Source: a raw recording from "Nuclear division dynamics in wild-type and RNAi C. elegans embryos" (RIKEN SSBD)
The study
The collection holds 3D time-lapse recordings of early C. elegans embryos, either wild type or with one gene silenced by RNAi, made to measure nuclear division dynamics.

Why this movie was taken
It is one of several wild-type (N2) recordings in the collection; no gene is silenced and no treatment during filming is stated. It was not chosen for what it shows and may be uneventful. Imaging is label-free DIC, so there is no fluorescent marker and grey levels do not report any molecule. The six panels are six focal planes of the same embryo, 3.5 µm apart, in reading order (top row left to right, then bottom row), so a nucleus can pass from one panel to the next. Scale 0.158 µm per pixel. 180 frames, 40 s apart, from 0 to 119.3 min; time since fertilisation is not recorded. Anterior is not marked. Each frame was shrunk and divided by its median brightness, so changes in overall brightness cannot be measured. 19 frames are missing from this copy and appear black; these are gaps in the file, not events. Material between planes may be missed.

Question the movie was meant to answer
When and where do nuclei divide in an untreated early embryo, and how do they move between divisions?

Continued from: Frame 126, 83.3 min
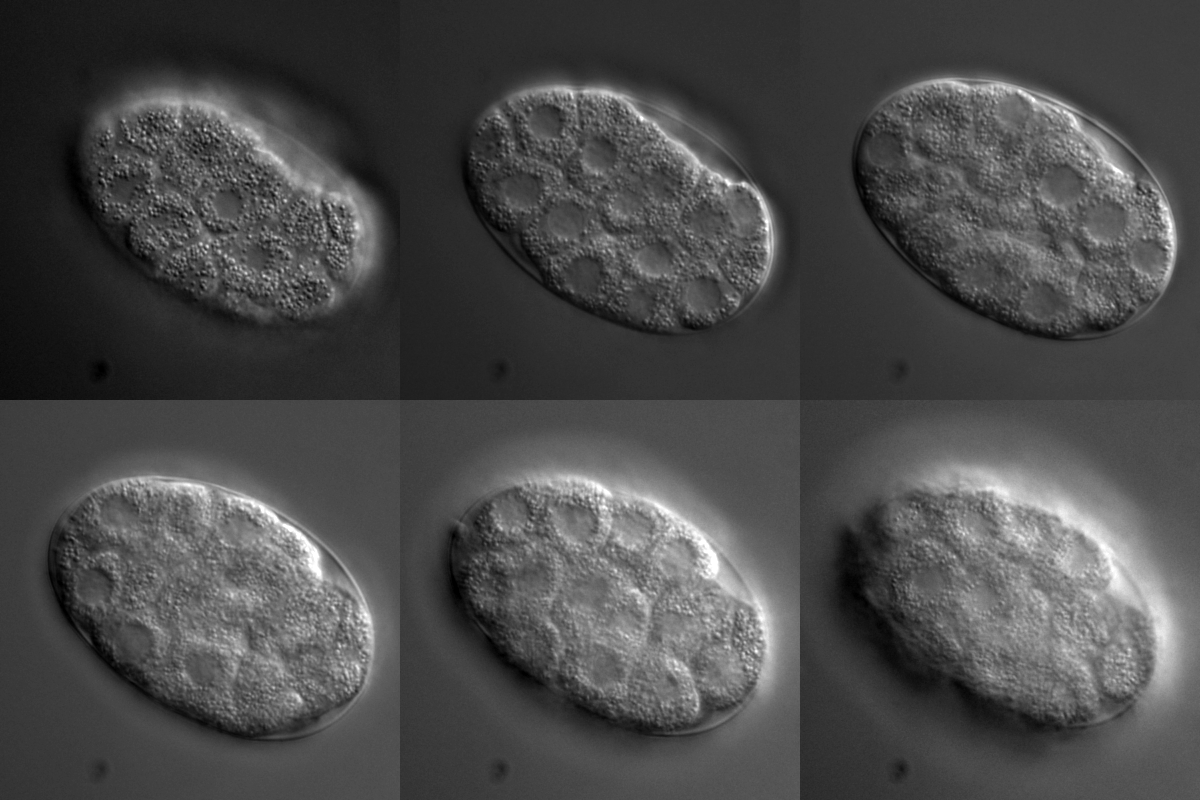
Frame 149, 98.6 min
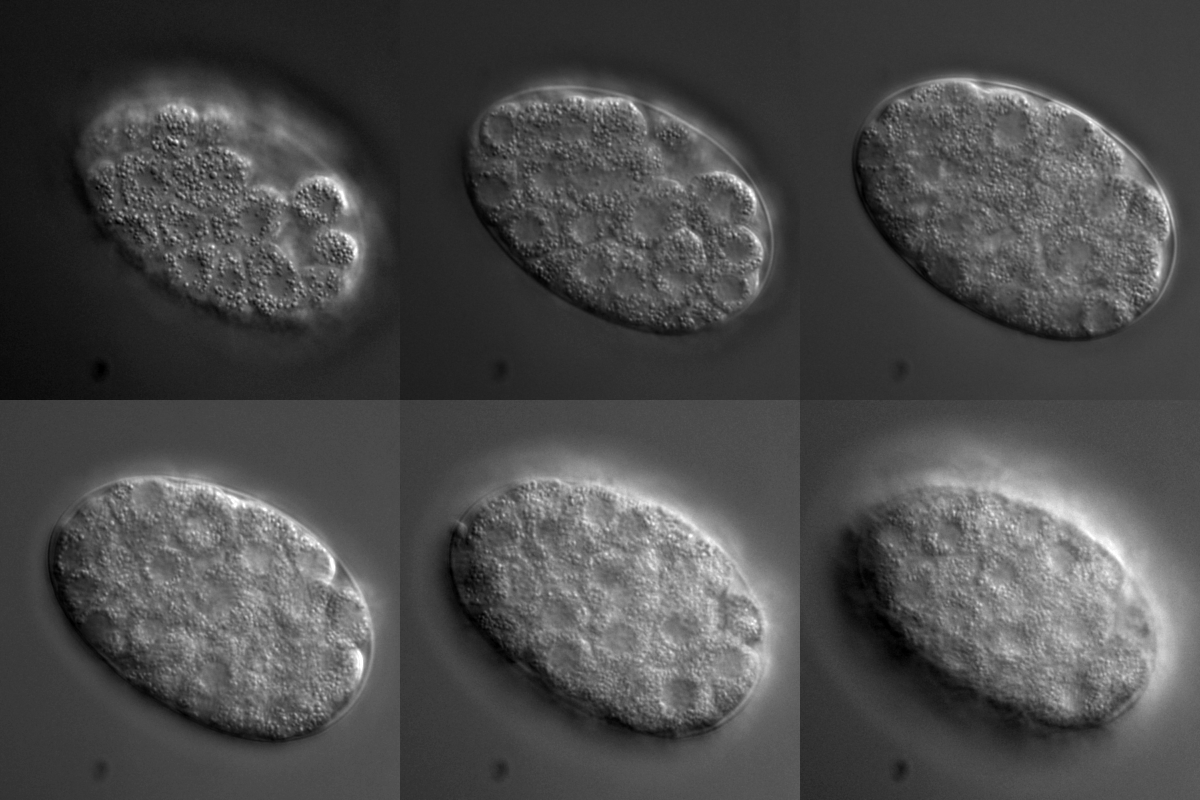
The AB lineage has passed through its 16-to-32 round, probably taking the embryo beyond 40 cells, while Ea and Ep sink inward and then divide. AB cells rounded around intact nuclei at 86.0 min, and many nuclei blurred at 88.6 min, consistent with envelope breakdown. Smaller, more numerous nuclei were visible by 96.0 min, as expected when cleavage proceeds without growth.

Meanwhile, the ventral concavity deepened into a cleft by 88.6-93.3 min. The nuclei of Ea and Ep each moved about 2-3 µm deeper, Ep's passing into the fourth plane, and by 92.6 min small cells lay between Ea and the shell. By 98.6 min, rounded cells had filled much of the gap in the middle planes, although it remained open in the first. This supports ingression over simple post-mitotic flattening.

Ea's outline faded at about 93-94 min and Ep's by 96 min, and new nuclei appeared in their place by 98.6 min. They probably divided some 40 min after their birth, matching their known long cycle of about 42 min (PMC4152275).

Over the posterior edge of the gap, two cells each with a nucleus, probably P4 and D, rounded apart into separate lobes by 98.6 min. Several ventral anterior cells then lost clear nuclei, perhaps MS descendants entering mitosis after AB.

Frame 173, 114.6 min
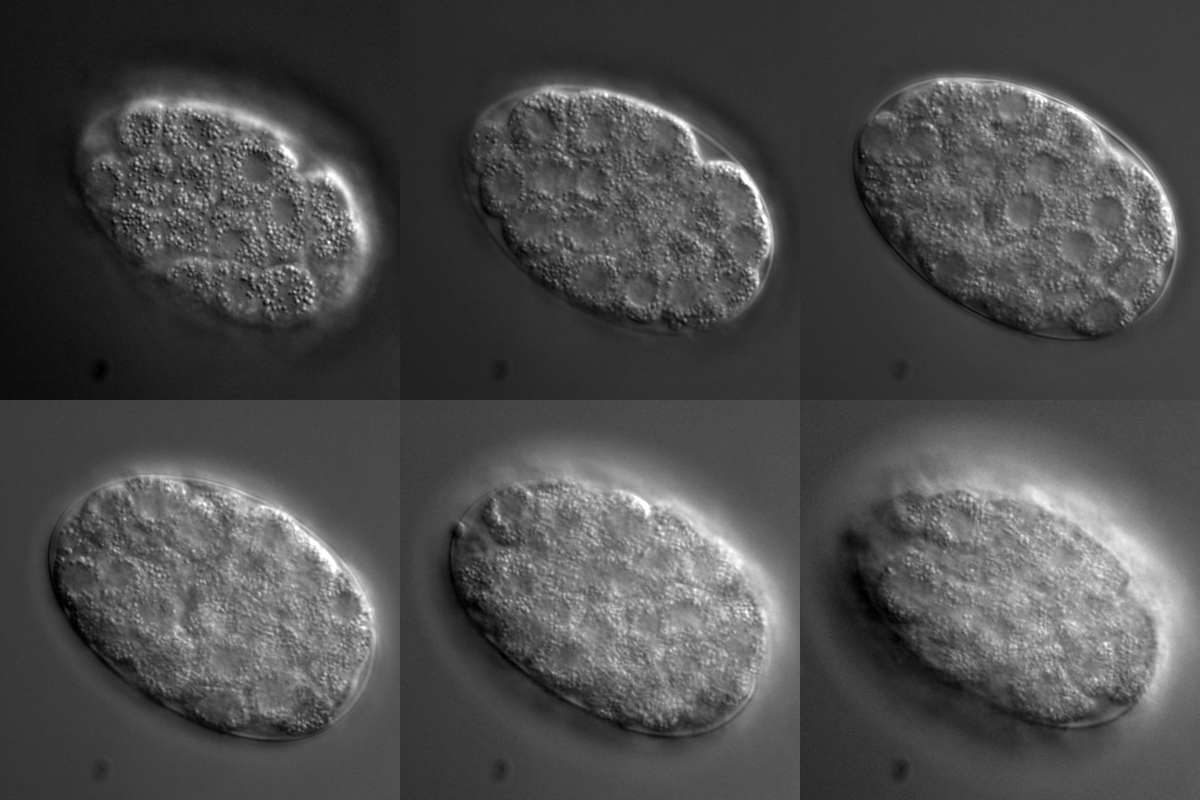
The embryo has partly closed its ventral gap and now appears to be entering another round of AB mitosis. Ventral anterior cells, probably MS descendants, first rounded into separate lobes at about 100-101 min, and clear nuclei were back there by 102.6-104.6 min, consistent with a completed division. In the first plane, the open space at 98.6 min narrowed through 104.0 min and by 109.3 min was mostly a notch, while the two posterior lobes flattened against each other. This fits neighbours converging over internalising cells, helped by adhesion spreading after division, but a notch persists in the first two planes, so closure is incomplete.

Inside the posterior half, four large nuclei stay in place through the interval and are crisp in the third plane by 114.6 min. They occupy the sites where Ea and Ep lost their outlines, so they are probably the four E granddaughters, although depth sampling leaves some doubt.

AB nuclei were distinct through about 112.0 min. By 114.6 min many in the last planes, and some in the second, had blurred, while the dorsal-anterior margin became scalloped, consistent with cortical rounding and envelope breakdown. The roughly 26 min since the previous AB round matches the preceding interval and exceeds earlier ones, fitting the known lengthening of cycles (PMC4309120). A sharp cleft also isolates a row of rounded dorsal-posterior cells, perhaps C or AB descendants.

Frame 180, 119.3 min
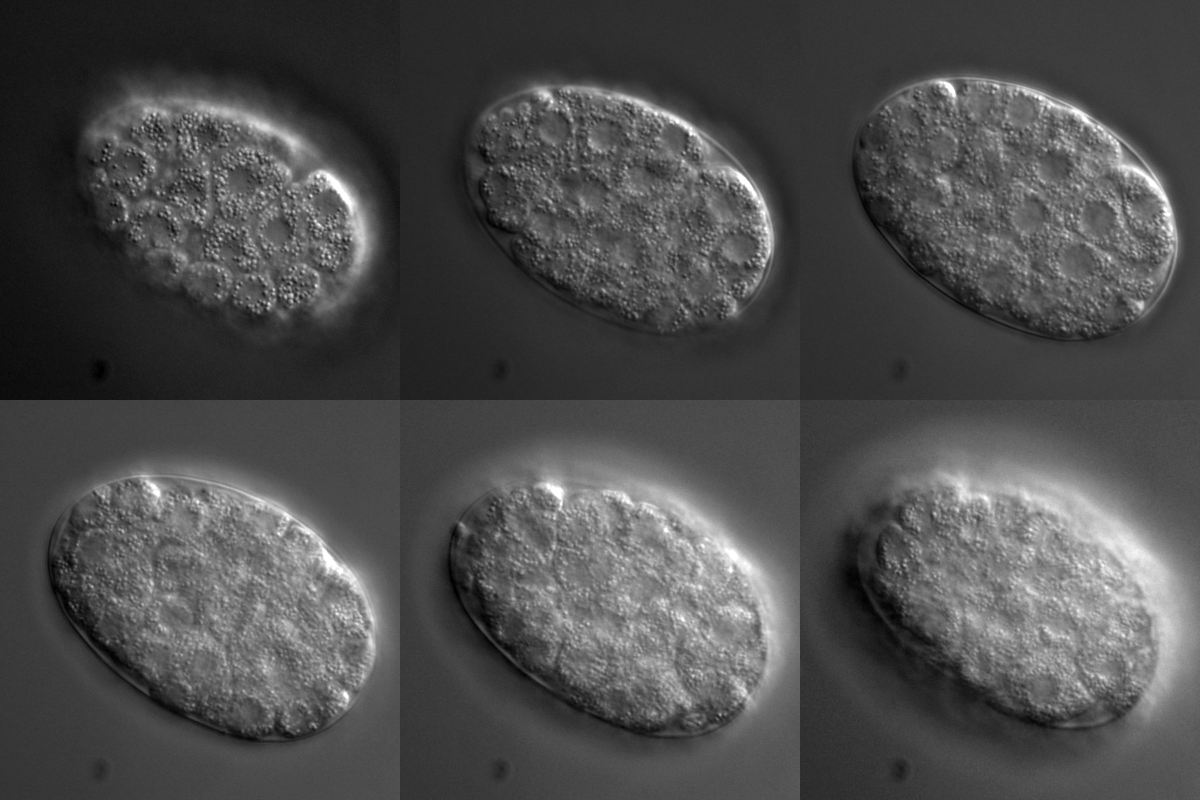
The AB lineage is carrying out the mitotic round that began around 114.6 min, probably from 32 toward 64 cells, while the interior posterior cells stay out of it. Rounded lobes and deep clefts formed in the last plane at 115.3-116.0 min, and smaller lobes had appeared there by 119.3 min, as expected from cleavage. Smaller nuclei are now distinct in the first two planes, so many AB daughters have probably rebuilt their envelopes; poor contrast in the last planes leaves completion there uncertain.

The dorsal-posterior cells isolated by a cleft at 114.6 min are now a chain of smaller, rounded cells, and the cleft has closed, consistent with division and renewed adhesion.

The four large nuclei inside the posterior half remain intact in the third plane. They have held their places for about 20 min through this AB round, which fits E granddaughters on their own slower cycle; other descendants cannot be fully excluded. The ventral notch has shallowed in the second plane but persists in the first, so closure is still incomplete as the recording ends.

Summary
The embryo partitions one egg into lineages by nuclear cycling, spindle positioning and cytokinesis, without evident overall growth. Pronuclei met off centre at 0 min, centred by 2 min, and the zygote cleaved unequally into AB and P1 by 8.7 min. AB cleaved at about 19-21 min and P1 by 22 min. Later rounds remained staggered: AB cells at about 32-33 min, EMS at 36-37, P2 at 39-42, AB cells again at 47-48, MS at 53-55, E at 54-55 and C by 58. Further AB rounds began near 63, 88 and 114 min; P3 divided with the first of these, followed by MS daughters at 73-75, C daughters at 80-83 and probably E daughters at 93-98. Cells repeatedly rounded, cleaved, then flattened together as nuclei re-formed, probably reflecting changes in cortical tension and adhesion within the rigid shell. A ventral gap opened from 70.6 min, deepened as Ea and Ep sank inward, and later narrowed, consistent with gastrulation. In other work, PAR polarity and cell signals set spindle positions and timing; DIC shows their likely outcomes. Names after the eight-cell stage are inferred from position and order of division.

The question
The movie answers this partly. Early timing and placement are clear: pronuclei met posteriorly (0 min) and centred before the first division, AB preceded P1 (18.7-22 min), and AB daughters separated mainly through depth (33.3 min), before EMS and P2. At 48 min AB cells divided while MS, E, P3 and C kept smooth nuclei. Between divisions, nuclei enlarged and moved: P1's shifted toward AB before mitosis, those of ABa and ABp moved from their shared boundary into the cell interiors (24-28.7 min), and those of Ea and Ep sank about 6 and 4 µm from the ventral margin (70-93 min). After about 58 min, rounds remain recognisable (73.3 and 119.3 min), but coarse depth sampling, missing frames and poor contrast in deep planes prevent complete tracking and confident names for most cells.

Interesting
1. AB daughters in the last planes lay farther anterior in both pairs at 33.3 min, which could reflect chiral cortical flow, the mechanism supported in other embryos (PMC4269833). The skew is fairly clear; handedness is unconfirmed because focal direction is unstated. Imaging cortical myosin in embryos of known orientation, and perturbing flow, would test this.

2. AB mitoses began near 17, 31, 46, 63, 88 and 114 min, so the interval rose from about 14 to 26 min, with the largest increase before the 88 min round. Slowing is well supported, but the exact step is uncertain. Falling cell volume could contribute, since AB cycle length correlates moderately with cell size in other work (PMC4309120), as could changing cell-cycle regulators; histone-GFP tracking with altered embryo size or ploidy would separate these.

3. Ea and Ep moved inward under the ventral gap, lost their nuclear outlines at 93-96 min, about 20 min after the MS daughters entered mitosis, close to the 19 min reported for wild type (PMC4152275). Four nuclei then appeared at their sites and stayed intact through the last AB round, so they are probably E granddaughters inside the embryo; confidence is moderate. The notch left at 119.3 min lies farther posterior than at 73.3 min and may be another cleft. An endoderm reporter with membrane and myosin markers would test ingression.

